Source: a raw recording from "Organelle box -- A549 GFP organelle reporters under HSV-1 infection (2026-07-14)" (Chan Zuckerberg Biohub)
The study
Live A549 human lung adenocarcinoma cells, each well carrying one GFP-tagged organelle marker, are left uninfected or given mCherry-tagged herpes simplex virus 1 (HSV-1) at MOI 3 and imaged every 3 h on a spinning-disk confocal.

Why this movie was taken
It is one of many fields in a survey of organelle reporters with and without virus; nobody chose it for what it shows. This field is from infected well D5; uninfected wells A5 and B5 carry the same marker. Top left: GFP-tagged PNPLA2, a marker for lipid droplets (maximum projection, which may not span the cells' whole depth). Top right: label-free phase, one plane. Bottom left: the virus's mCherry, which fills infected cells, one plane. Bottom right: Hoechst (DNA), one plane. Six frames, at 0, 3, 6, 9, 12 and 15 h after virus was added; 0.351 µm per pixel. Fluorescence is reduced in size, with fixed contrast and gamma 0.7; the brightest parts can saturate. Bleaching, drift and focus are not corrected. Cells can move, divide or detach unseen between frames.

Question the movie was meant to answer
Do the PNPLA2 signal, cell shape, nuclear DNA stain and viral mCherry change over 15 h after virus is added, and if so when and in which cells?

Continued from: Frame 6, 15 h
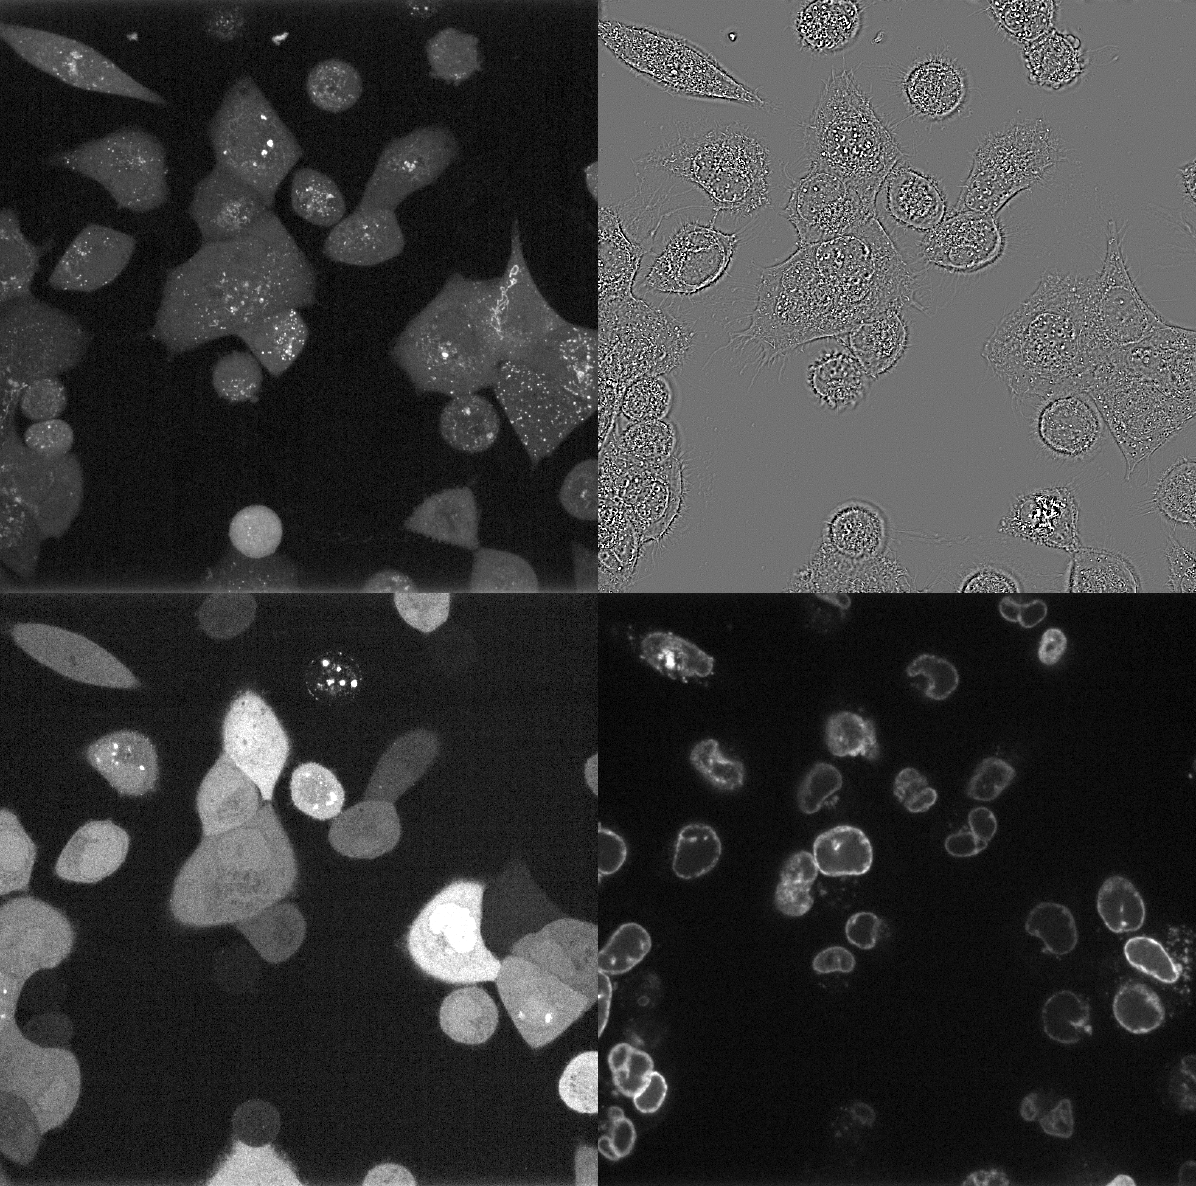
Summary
These A549 cells keep the lipase PNPLA2 partly on lipid droplets, where it begins triglyceride release, and partly in the cytosol. At 0 h the cells are mostly flat, with PNPLA2 puncta often clustered around nuclei and no viral mCherry. By 3 h many cells have contracted onto retraction fibres, and mCherry is barely detectable in just one, a contracted cell with a crescent nucleus. Viral expression becomes clear at 6 h in a subset and reaches most cells by 9 h, while latecomers such as the former spindle and a blebbing cell turn faintly positive only at 15 h. This spread probably reflects uneven viral dose, entry and expression speed. Infected nuclei become hollow, with Hoechst rims, as expected if replication compartments push chromatin outward [PMC6832731]. The central cell shows this at 9 h, when its mCherry is barely detectable. From 6 h mCherry gathers in foci in some cells, and by 15 h it forms a large mass over one nucleus. Several cells re-spread, so contraction is partly reversible. PNPLA2 puncta persist throughout, though fewer, while its diffuse signal dims in many cells.

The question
The movie and its controls answer partly. Viral mCherry clearly rises: one trace at 3 h, just under half of nuclei at 6 h, about two-thirds at 9 h and about nine in ten at 15 h. Uninfected wells stay at background. Chromatin shifts to rims mainly between 3 and 6 h, in about half of measurable nuclei by 6 h, then in others through 12 h and sometimes ahead of strong mCherry; uninfected nuclei rarely look rimmed. Cell area falls by nearly a quarter by 3 h and about 45% by 9 h, whereas uninfected cells spread, and their nuclei increase in number with visible mitoses. Nuclear number here stays about level, with no mitotic figure seen. Contraction therefore goes with the virus-treated wells, though it precedes mCherry in most cells. PNPLA2 gives the weakest answer. Total puncta fall by about half over 15 h, but puncta per cell area fall by about a quarter, within the 24–43% lost in uninfected fields. Diffuse signal dims by about a fifth, no more than in uninfected fields, so bleaching may suffice. Cell thickness and projection also confound it, and a modest viral effect on lipase cannot be separated.

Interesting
First, two nuclei share one mCherry field in the central cell from 9 h, yet one is rimmed and the other textured. Cytosolic PNPLA2 took an intermediate level when the neighbour vanished. Fusion could have delivered viral product to a nucleus not yet replicating virus. HSV-1 infections rarely fuse cells [PMC5962101], so I am moderately sure of fusion, less of the explanation; a membrane dye, z-stacks and ICP8 staining of each nucleus would test both.

Second, PNPLA2 forms a beaded, branching network at 15 h in the weakly mCherry-positive triangular cell, and finer strands at 6 h in a nearby rounded cell. Droplets may be aligned on microtubules, or lipase may sit on ER or mitochondria. Two cells are few, so confidence is low that the virus causes it; a neutral-lipid dye with ER, mitochondrial and tubulin markers would distinguish these.

Third, one rounded cell has mCherry foci with almost no diffuse signal from 6 to 15 h, over its nucleus and, from 9 h, around its edge. It retains diffuse PNPLA2, which argues against gross leakage. The foci could be assembled particles, endocytosed virus or aggregates, as some tagged capsid proteins form in nuclei [PMC3432071]. The pattern is clear, its meaning uncertain; identifying the tag and staining capsid and lysosomes would help.

